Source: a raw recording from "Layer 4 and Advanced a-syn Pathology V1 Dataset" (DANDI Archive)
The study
Alpha-synuclein preformed fibrils, which seed Lewy-like aggregates, were injected into mouse primary visual cortex (V1). Neuronal calcium was then imaged in vivo, in layer 4 at 3-6 months and in another mouse line at a later stage of pathology.

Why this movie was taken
It is one of many runs collected to follow V1 activity after injection. This is a spontaneous run (spont01) in live Scnn1a-Cre:GCaMP8s mouse 1160, 5 months after injection; the file does not say whether it received fibrils or was a control. GCaMP8s, mainly in layer 4 excitatory neurons, brightens when they fire; it does not label aggregates. Left: two-photon fluorescence, fixed contrast. Right: rise above each pixel's 30th percentile in this clip, black 0% to white +61%; fine speckle is noise and embossed edges are tissue motion. Raw frames 2114-2713 of 3000 (10 per second) were averaged in fours, giving 150 frames 0.4 s apart, so brief events are blurred in time. Frames were rigidly aligned (largest shift 5 px), downsized and smoothed. No stimulus is listed; spatial scale is not recorded. The clip was not chosen for its content and may be uneventful.

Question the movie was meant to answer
What spontaneous calcium activity, if any, do the labelled V1 neurons show, and how is it distributed across cells and time?

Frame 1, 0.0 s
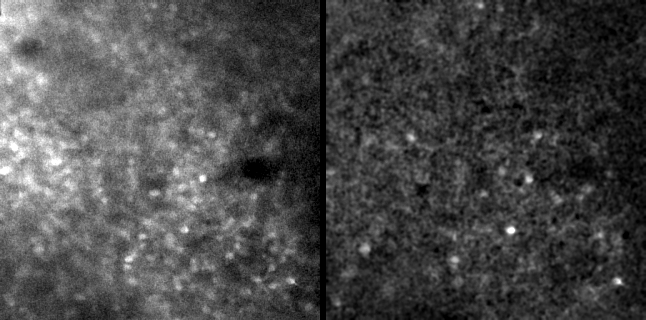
Layer 4 of mouse primary visual cortex is the main entry point for visual signals from the thalamus. Its excitatory neurons, most of the cells carrying GCaMP8s here, combine that input with strong recurrent excitation and local inhibition, then pass activity mainly to layer 2/3. Each spike opens voltage-gated calcium channels, and the calcium that enters binds GCaMP8s, which brightens quickly and fades as calcium is pumped out. With no stimulus listed, this run probes the circuit's own ongoing firing. In other work, injected alpha-synuclein fibrils draw the native, normally presynaptic protein into Lewy-like inclusions in cortical neurons (PMC7948797), and seeding raised spontaneous activity and synchrony in layer 2/3 of somatosensory cortex after nine months (PMC8643497). Whether this mouse received fibrils is unknown, and GCaMP cannot show aggregates.

At this moment the network is sparsely active. Fewer than a dozen compact, scattered spots stand clearly above their own baselines, strongest in two cells or processes in the lower half of the field. Many sites that are bright in raw fluorescence show little rise, so their brightness probably reflects indicator level or resting calcium rather than current firing. The diffuse glow is probably neuropil and out-of-focus label; the dark, unlabelled gap is probably a blood vessel.

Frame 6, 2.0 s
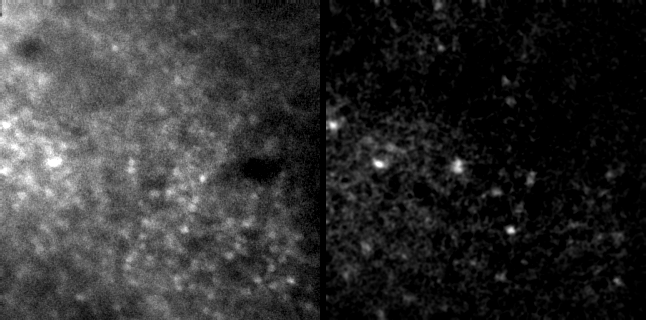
Activity has passed to a different small set of neurons, or their processes, rather than recruiting the whole layer. A mid-field site switches on abruptly at 1.2 s and is still elevated at 2.0 s, by which time its signal has spread into an adjoining spot, perhaps a neighbouring process or cell. A second site to its left starts rising around 1.6 s and is stronger at 2.0 s, when another brightens at the left edge. GCaMP8s decays within a few hundred milliseconds after isolated spikes in other work, so these lasting signals probably reflect short bursts. The staggered onsets could come from shared recurrent drive or chance; one sequence cannot tell.

The strongest lower cell from the start dips, then recovers by 2.0 s, while the lower-right one flares again at 1.2 s and fades, suggesting intermittent firing. The diffuse background rises at 1.2 s and falls by 2.0 s, but tissue motion could contribute, so I would not call it synchronous neuropil activity.

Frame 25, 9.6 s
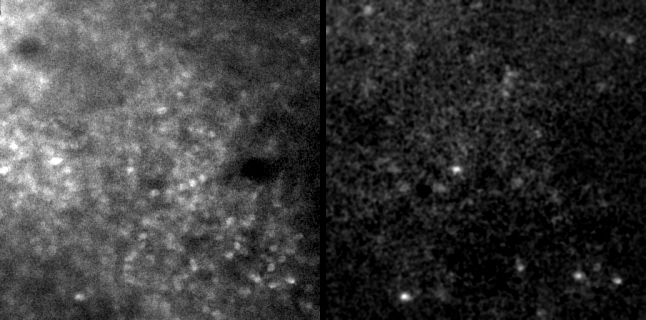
Activity keeps turning over among a few scattered neurons or processes, with no field-wide burst, but several members fire for many seconds. In mid-field the spot that came on first, at 1.2 s, is weak by about 4 s and gone by 6 s, while the adjoining spot that followed it stays elevated through 9.6 s. They are therefore probably two cells or processes, and the lasting signal belongs to the second. Eight seconds is far longer than GCaMP8s decay, so "short bursts" in my last note undersells it; repeated firing or slowly cleared calcium is more likely.

It is not alone. A pair on the right comes on at about 2.4 to 2.8 s and fades only after 6 s, and the far lower-right site remains above baseline throughout. Elsewhere, the site to the left of mid-field declines through 7.2 s, and two spots nearby rise briefly at 8.4 s. A lower site flares at 8.4 s, and by 9.6 s others along the bottom dominate. Staggered, unequal durations suggest each cell weighs its own mix of recurrent drive and inhibition.

The background drop at 3.2 s spans nearly everything in similar proportion while labelled cells stay in place, so a brightness change or falling diffuse calcium signal is likelier than a focus shift or network silencing.

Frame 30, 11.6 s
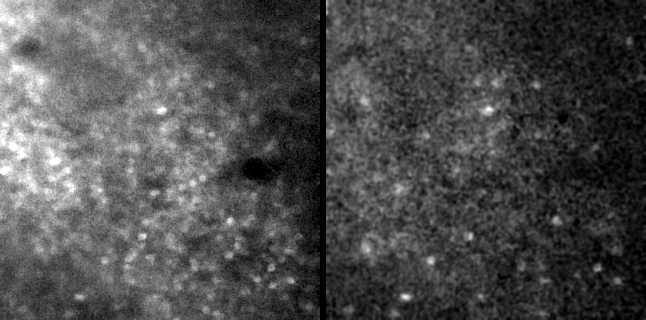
The active set turns over again, and the long-lasting mid-field site finally goes quiet. It is still elevated at 11.2 s but has lost about half its rise by 11.6 s, even as its surroundings brighten, so the fall is probably real: firing ends and calcium is cleared. A site to its left jumps at 10.4 s, then fades over about a second, the fast-rise, slower-decay shape expected of a brief burst. A lower cell or process comes on from 10.0 s and lasts, an upper-middle one flares at 11.6 s, and the lower-left one stays active throughout.

A compact dark spot beside the left site, about 20% below its own baseline since the start, returns to baseline in a single step at 11.6 s. It probably marks a usually active neuron that had been quiet, though focus drift could mimic this.

The field-wide dip at 10.8 to 11.2 s spares the positions of active sites, which argues against network silencing. At 11.6 s cells and diffuse label rebound together by nearly a fifth without moving or blurring, so a brightness change common to the whole image is likelier than motion; neuropil activity could add to it.

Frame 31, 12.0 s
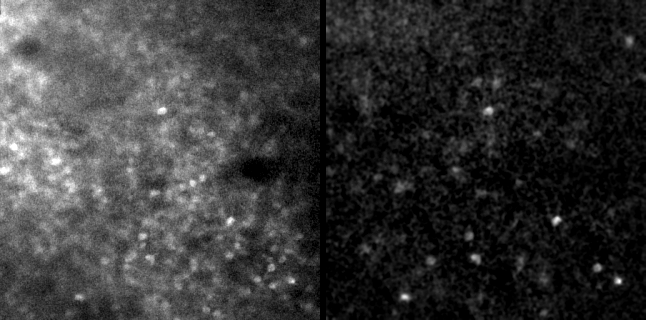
A few neurons, or their processes, become more active while others fade, so firing remains sparse and cell-specific. Two sites in the lower right brighten sharply within one 0.4 s step, each gaining about 20% over its surroundings, and another comes on in the lower middle. Their near-simultaneous rise could reflect shared recurrent or thalamic input, but one coincidence at this time resolution cannot separate that from chance. The upper-middle site that flared at 11.6 s is still climbing and the lower-left site stays elevated, so those cells are probably still firing. Several left-side sites weaken, although part of that follows the general dimming.

The diffuse signal falls by about a tenth across nearly the whole field as these compact sites rise. The labelled cells stay sharp and in place through the fall, so a focus shift is unlikely; the vessel's dark edge spreads only because its surroundings are dimmer. Less synchronous neuropil activity or a brightness change could explain the drop, and since both would lower the whole field, the selective rises are probably real calcium entry.

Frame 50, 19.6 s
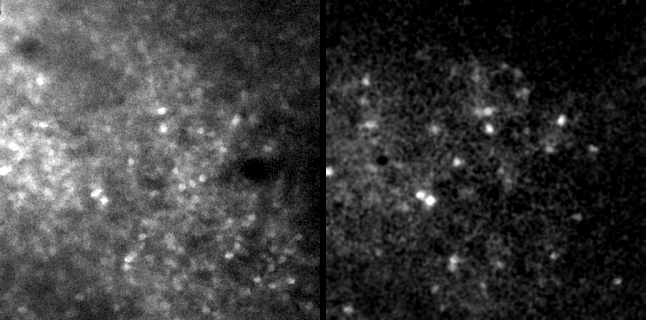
Activity moves from the lower-field neurons or processes to a new scattered group in the middle and left, several of which join almost together. The lower-middle and most lower-right sites fade by 16.0 s. The upper-middle site holds a plateau from about 12.4 to 16 s and weakens modestly by 18.8 s, lasting long enough to suggest repeated firing.

A left-edge site is strong from 14.8 s. Then separated sites come on within 0.8 s: the mid-field site jumps at 16.8 s, one member of a left-centre pair at 17.2 s, and its partner, a site above the vessel and one just below the upper-middle cell at 17.6 s. Shared recurrent or thalamic input would produce such a cluster, though independent inputs could overlap by chance. Afterwards the first member of the pair stays high while its partner dips and strengthens again by 19.6 s, and a third spot fades, so these are probably separate cells or processes with different sustained drive.

A left-side site bright in raw fluorescence at 12.0 s sinks gradually after 14 s to a compact dip about 15% below its baseline, supporting a usually active neuron gone quiet, though focus drift remains possible. Compact signals persist through the background dip at 18.4 s, again arguing against network silencing.

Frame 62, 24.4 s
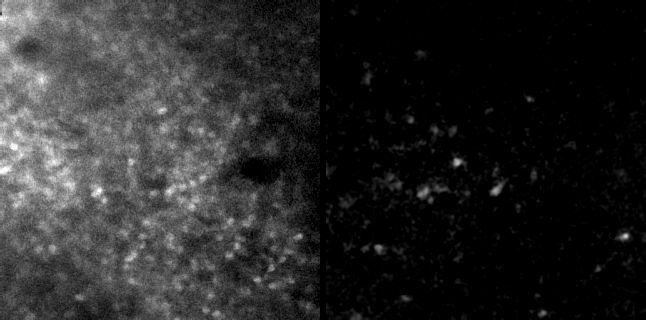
The left-centre pair, with several other neurons or processes, strengthens and then quiets, while new sites on the right and along the bottom take over. Both members of the pair are strong from 20.4 to 21.6 s but end differently: the right one declines gradually from 22.0 s, while the left one holds until 22.8 s and then halves within one 0.4 s step. Separate cells or processes with separate drive fit this better than signal mixing, though they may still share some input. A left site beside the compact dip and a lower-middle site fade over the same seconds.

The field also dims at 22.8 s, and the labelled cells blur slightly from about 21.2 to 23.2 s, so a small tissue movement could contribute. When the background partly recovers at 23.6 s, however, the pair and the upper-middle sites stay weak, so reduced firing and calcium clearance are probably the main cause. A far-right site comes on abruptly at 22.0 s, before the dimming, and lasts to 24.4 s; another, left of the vessel, joins at 23.6 s. One mid-field site stays elevated throughout, probably through repeated firing, so the dimming again does not look like network silencing.

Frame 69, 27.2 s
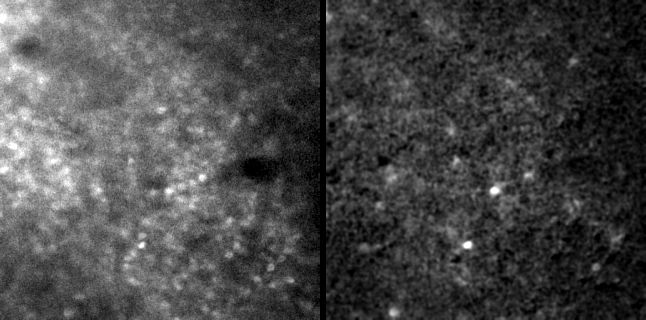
Two neurons, or their processes, now fire strongly while much of the earlier active group quiets. A lower-middle site, not standing out at 25.6 s, is intense by 26.4 s and stays so through 27.2 s, so a burst or repeated spikes probably keep calcium entering. The site left of the vessel fades to about half its earlier rise by 26.4 s, then recovers weakly at 26.8 s and sharply at 27.2 s. This recovery suggests the cell paused and was driven again, perhaps by recurrent or thalamic input. A bottom-left site also comes on at 27.2 s.

The left-centre pair fades by 26.4 s, the far-right site weakens, and the long-active mid-field site declines even as the background rises, consistent with less firing and calcium clearance. The diffuse rise at 26.8 to 27.2 s could include neuropil activity or a general brightness change; labelled cells also shift and blur slightly at 27.2 s, so movement may shape part of it. The compact left-side dip, visible again against this brighter background, remains consistent with a quiet neuron.

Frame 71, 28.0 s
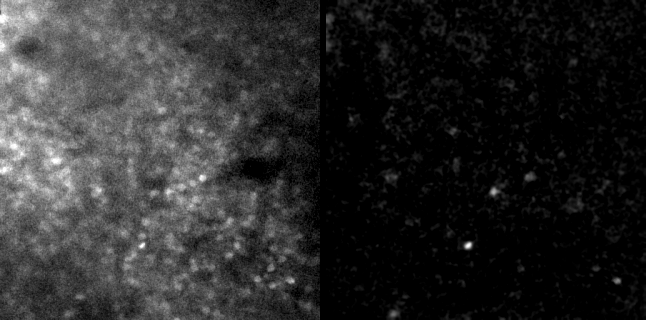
Neighbouring parts of the layer are being driven on different schedules, with one neuron, or its process, holding steady while others join. The lower-middle site stays strong through 28.0 s, about 1.6 s after it became intense. GCaMP8s would probably have faded by then after a single burst, so repeated spikes are likely. The site left of the vessel looks much dimmer after its 27.2 s peak, but most of that follows the general dimming: compared with its immediate surroundings it holds at 27.6 s and keeps about three quarters of its rise at 28.0 s, so it is probably still firing or only starting to clear calcium. The bottom-left site likewise keeps most of its rise.

A lower-right site switches on at 27.6 s, against the falling background, and persists at 28.0 s, so new calcium entry is probable.

The diffuse signal drops by about a tenth almost everywhere. Labelled cells are sharper and better placed at 28.0 s than at 27.2 s and dim along with their surroundings, which fits a brightness change common to the field, or less diffuse neuropil calcium, better than a focus shift or network silencing.

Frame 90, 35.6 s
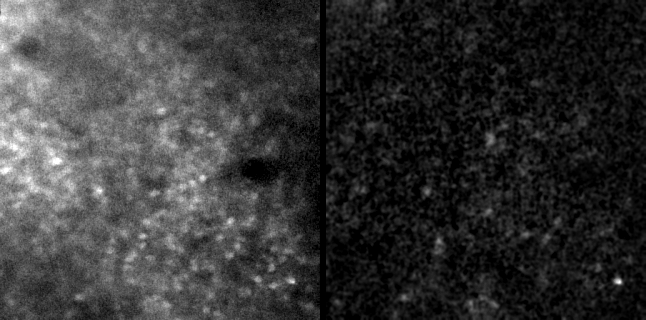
One neuron, or its process, keeps firing at the lower right while its active neighbours drop out, so a single cell can stay driven as the set around it changes. The lower-right site stays elevated from 27.6 s to 35.6 s and tends to strengthen. Eight seconds far outlasts GCaMP8s decay, so repeated spikes are likely, though slow calcium clearance could contribute.

The lower-middle cell, intense at 28.0 s, is much weaker by 29.2 to 30.4 s and nearly gone by 31.2 s, as expected when firing ends. The site left of the vessel holds through about 30 s, then fades. At 31.2 s, as it fades, one site just below it and another in the lower middle-right brighten within the same 0.4 s step, with a few weaker scattered rises, and most have weakened by 33.2 s. Shared input might recruit them together, though two clear sites are few enough for chance. From 32.4 s, an upper-middle site remains modestly active, without any field-wide burst.

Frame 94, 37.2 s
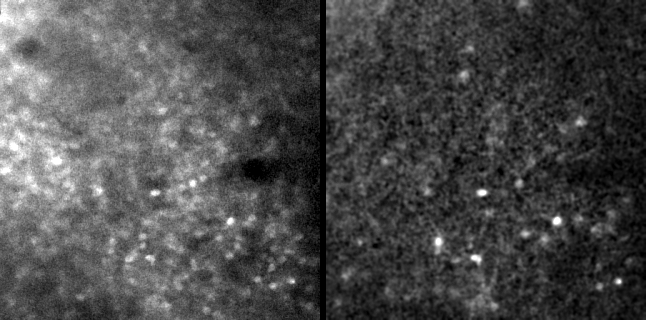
Several separated neurons, or their processes, become active in near step, a joint recruitment within a layer that stays mostly quiet. A mid-field site is faint at 36.0 s. By 36.4 s it is strong, along with one below and to its left, and a third below the vessel also rises. These hold or dip at 36.8 s, then all intensify at 37.2 s, when a lower-middle site, weak until then, joins abruptly. This stepwise build-up suggests repeated bursts adding calcium before it is cleared. Shared thalamic or recurrent input could align the cells, as it might have at 17.2 to 17.6 s, though chance overlap remains possible.

The first rise occurs against a dark background, so it is probably real calcium entry. The background lifts at 37.2 s and may inflate the final jump, but far less than these sites gain over their surroundings, and labelled cells stay in place, so motion is an unlikely cause; a brightness change or neuropil activity could explain the lift. The long-active lower-right site persists, slightly weaker, so its cell does not follow this joint increase.

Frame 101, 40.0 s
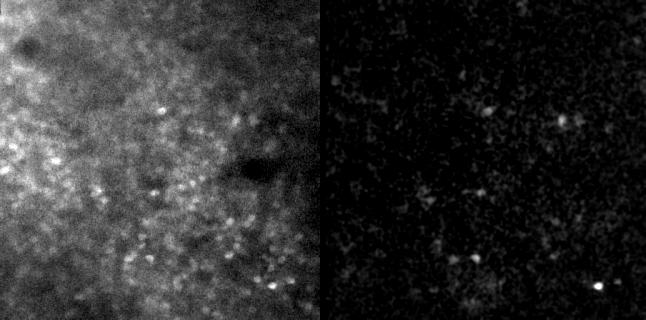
The jointly active neurons, or their processes, separate as quickly as they came together, so this looks like brief shared recruitment and not a stable co-active group. The site below the vessel and the one below and left of mid-field weaken from 37.6 s and are modest by 38.0 s, probably because firing stops and calcium is cleared. The mid-field site stays strong through 38.0 s, then declines unevenly. The lower-middle site is still bright at 39.6 s, well beyond the decay of a single burst, so repeated spikes are likely. The cells may share a trigger yet differ in sustained drive or inhibition.

New sites take over. At the lower right, activity passes from one spot to its neighbour, which appears strongly at 38.0 s, dips, then dominates from 39.2 to 40.0 s. Both are separate in raw fluorescence, so motion alone is unlikely. An upper-middle site brightens from 39.2 s, peaking at 39.6 s, and one above the vessel strengthens. These persist through the background fall at 40.0 s, which again argues against network silencing.

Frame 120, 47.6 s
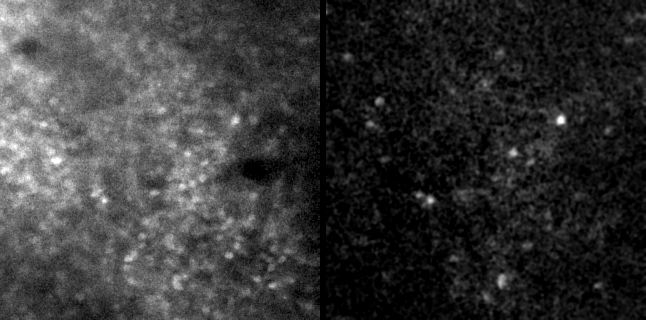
Activity drains from the lower right, and at 45.6 s a scattered set of neurons, or their processes, switches on together, the most tightly aligned recruitment of the clip so far. Within one 0.4 s step both members of the left-centre pair, two sites left of and above the vessel's inner edge, a left-side site and a weaker one below the vessel all jump; the strongest rises from 17% to 50% above its surroundings. The background is low and the cells stay in place, so this is probably real, near-simultaneous calcium entry, as shared thalamic or recurrent input would produce. It stops well short of a field-wide burst, and most members weaken over the next 2 s.

Before this, the lower-right site and its neighbour are both strong at 41.2 s, then weaken. A mid-field site brightens at 40.4 s and is nearly gone by 45.2 s, as expected when firing stops. Another left site strengthens from 43 s, peaks around 44.4 to 45.6 s and fades by 47.6 s. A bottom-middle site peaks at 42.8 s and persists, probably through repeated firing. The site above the vessel, weak from about 41.6 s, returns strongly at 47.6 s.

The left-centre pair starts together, but the left member leads until 46.4 s and the right one by 47.6 s, which favours separate cells or processes sharing some input.

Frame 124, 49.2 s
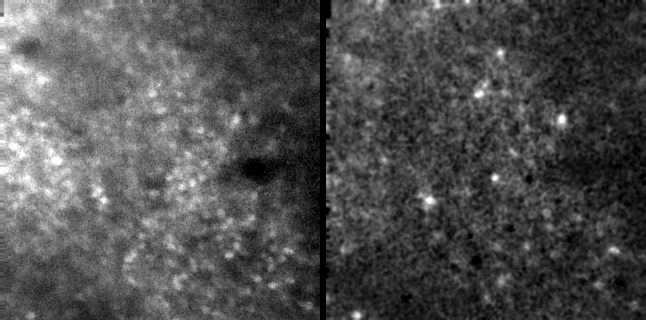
A few neurons, or their processes, fire on separate schedules until what is probably tissue movement complicates the reading at 49.2 s. The cell above the vessel peaks at 48.0 s and stays strongly elevated through all 1.6 s, so repeated spikes probably keep calcium entering. A site in the lower middle doubles its rise in one step at 48.0 s and fades by 48.8 s, as a brief burst would. A site left of the vessel switches on at 48.4 s, against a dark background, and holds, so new calcium entry is likely. In the left-centre pair, the right member dips at 48.0 s and surges at 48.8 s while the left one only declines, further favouring separate cells or processes with partly independent drive. The bottom-middle site fades, as expected when firing stops.

An upper-middle pair and a bottom-left site intensify at 49.2 s, but the field has shifted, dark spots appear beside active sites and the background lifts broadly, so motion may inflate these gains. In other work, movement and arousal raise V1 activity, so some of the diffuse rise could be neuropil; this movie cannot separate the two.

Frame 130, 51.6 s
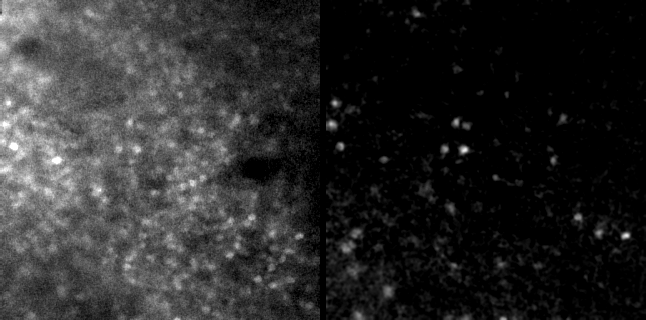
A compact group of neurons, or their processes, in the upper middle of the field is recruited in turn, probably by staggered recurrent or shared input. A close pair appears abruptly at 50.0 s. Its right member fades first, while a site just below rises from 50.8 s and that site's neighbour surges at 51.2 s. The pair's onset falls in a blurred, moving frame, but its persistence and the later rises favour real calcium entry over refocusing alone.

The bright sites of 49.2 s fade or weaken, including the left-centre pair and the cell above the vessel, as firing ends or tissue shifts. A site below the vessel switches on at 50.4 s, and at 51.2 s left-edge sites and the far-right site, last active near 22 to 25 s, begin to rise in the same step; the far-right one strengthens further at 51.6 s despite the dimming.

The blur is worst at 50.0 s and mostly gone by 51.2 s, as expected if the tissue moved and settled. The diffuse lift outlasts it, then falls by about 15% in one step at 51.6 s while cells stay slightly displaced, so the end of movement explains the collapse poorly; a brightness change or the end of a neuropil wave remain possible.

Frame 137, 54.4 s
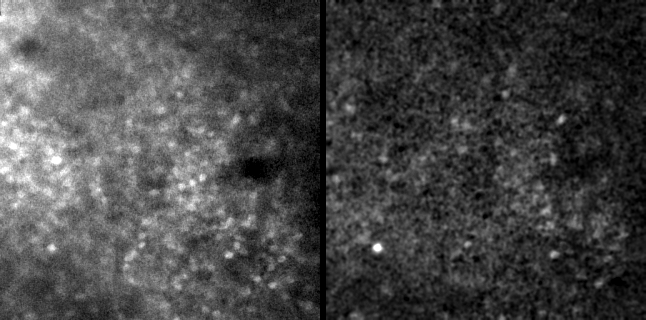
One neuron, or its process, in the lower left is recruited into strong, repeated firing while the upper-middle group shuts down, so activity again moves between a few cells without a field-wide burst. The lower-left site is modestly above baseline at 52.0 to 52.4 s, then more than doubles its rise in one step at 53.2 s against a dark background. It dips at 54.0 s and recovers by 54.4 s, so further spikes probably add calcium before the earlier load is cleared. It hardly stands out in raw fluorescence at 51.6 s but is a bright spot by 54.4 s, which supports real calcium entry.

The four upper-middle sites fade through 53.6 s and stay weak as the background recovers, consistent with firing ending. The far-right site keeps its own course: it holds until about 54.0 s and then drops abruptly, while one left of the vessel rises briefly around 53.2 s.

The background swings repeatedly, and at 54.4 s it lifts by about an eighth. Cells brighten in proportion with their surroundings and do not move, so a brightness change fits better than a focus shift, and neuropil activity cannot be excluded. The modest new rises above the vessel and at the lower right are therefore uncertain.

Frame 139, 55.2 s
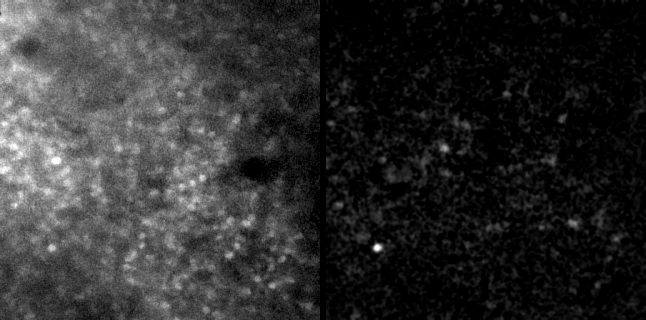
The lower-left neuron, or its process, stays strongly active while the weaker rises around it mostly fade, so the layer is again dominated by one well-driven cell. Its signal stands out through the whole 0.8 s as the background falls, and relative to its surroundings it is highest at 54.8 s, so its rise was not mainly a background effect. Prominent since 53.2 s, it has probably outlasted a single burst and been kept up by repeated spikes. It is a little dimmer by 55.2 s, perhaps as firing eases and calcium begins to clear, although the general dimming contributes.

The lower-left member of the earlier upper-middle group switches back on at 54.8 s and holds against the darker background, which favours new calcium entry in a cell that had been quiet for about a second. One below the vessel brightens in the same step and keeps most of its rise at 55.2 s. The uncertain lower-right rise is lost, and the one above the vessel is faint, so the background lift probably inflated both. The broad dimming spares these active sites, arguing against network silencing.

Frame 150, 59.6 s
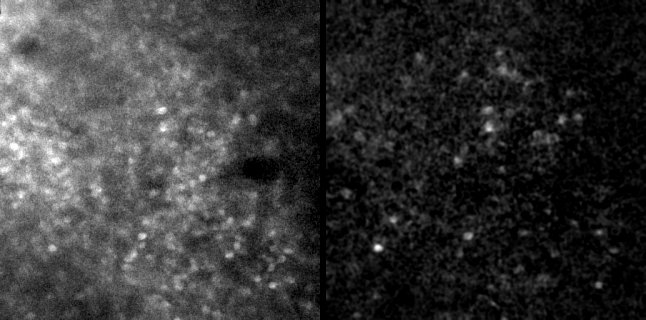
The lower-left neuron, or its process, keeps firing while activity passes from a bottom-middle site to several cells in the upper middle and above the vessel. The lower-left signal weakens around 56.8 to 57.2 s, then recovers by 58.0 s as the background falls, so renewed spiking probably refills calcium during partial clearance. The bottom-middle site switches on at 55.6 s, is strongest at 56.0 s against the darkest background, holds to 57.2 s and then fades, as expected when a run of firing ends.

A site above the vessel is active from 57.2 s and one in the upper middle from 57.6 s. The first declines slowly; the second persists to 59.6 s, when the cell just above it, the one active at 12.0 s, begins to rise and both are bright in raw fluorescence. Shared recurrent or thalamic input could start these cells close together, with different drive sustaining them.

The reactivated member of the upper-middle group fades, and the mid-field site near it, active at 1.2 s and again from 16.8 s, is active by 58.0 s. The modest background lift at 59.6 s makes the faintest rises uncertain.

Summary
Layer 4 excitatory neurons combine thalamic input with recurrent excitation and inhibition. When they spike, calcium enters and GCaMP8s brightens. In this run the labelled network stays sparsely active: of about 120 sites that rise at some time, around 8 are clearly elevated at once, never more than 19, and the active set changes within seconds. A mid-field spot stays elevated from about 1.6 to 11 s, and the far lower-right site from the start to about 19.6 s and again from 27.6 to 38.4 s, probably through repeated firing. Several separated sites join within 0.8 s near 17 s, and a left-centre pair is strong to about 22 s. A lower-middle cell turns on by 26.4 s. Separated sites build up together from 36.4 to 37.2 s, and six switch on in a single step at 45.6 s. Activity then moves through an upper-middle group near 50 to 51 s to a lower-left cell, strong from 53.2 to 59.6 s. The diffuse background swings repeatedly. Movement is evident near 21 to 23 and 49 to 51 s, but most swings brighten or dim cells and surroundings nearly in proportion without moving them, as a brightness change common to the whole image would. Neuropil activity, which is coherent over at least 200 µm in V1 in other work (PMC5519560), may add to them.

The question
The movie answers this partly. It clearly shows spontaneous, compact calcium rises in a small, changing subset of sites, spread across much of the field, most often in its middle and lower right. The frames at 12.0, 45.6 and 56.0 s show this best, because active sites stand out against a dark background. Durations vary: about a quarter of elevated periods last 1.2 s or less, another quarter 4 s or more. I saw no convincing field-wide burst. The broad lift at 0.0 s is ambiguous, and that at 49.2 s is affected by motion. Spike counts, exact timing and fine synchrony remain unresolved, as does whether each spot is a cell body. With treatment unknown, nothing here can be attributed to alpha-synuclein.

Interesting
Some sites stay elevated far longer than GCaMP8s decay, notably the far lower-right one (two runs of more than 10 s) and a mid-field one (about 10 s). This could mean sustained firing, slow calcium clearance or slow focus drift. I am fairly confident of the elevation, much less of the cause. Simultaneous cell-attached recording, with a calcium-insensitive reference, would test it.

The same sites are active again after gaps: the left-centre pair near 17 to 22 and 45 to 49 s, the far-right site at 22 and 51 s, and one below the vessel at 12 and 37 s. A subset may be unusually excitable or strongly driven. I am fairly sure they recur, but a minute cannot establish a stable subset. Longer runs, repeated across days, would help.

Onsets bunch in time more than independently shuffled onsets do, most strongly at 45.6 s, even when frames affected by motion are left out. Shared thalamic or recurrent input is a natural explanation; a shared brain-state change is another. My confidence in the bunching is moderate, since it rests on under a hundred onsets, and low in the cause. Faster imaging with pupil and running measurements, then thalamic silencing, could distinguish these.

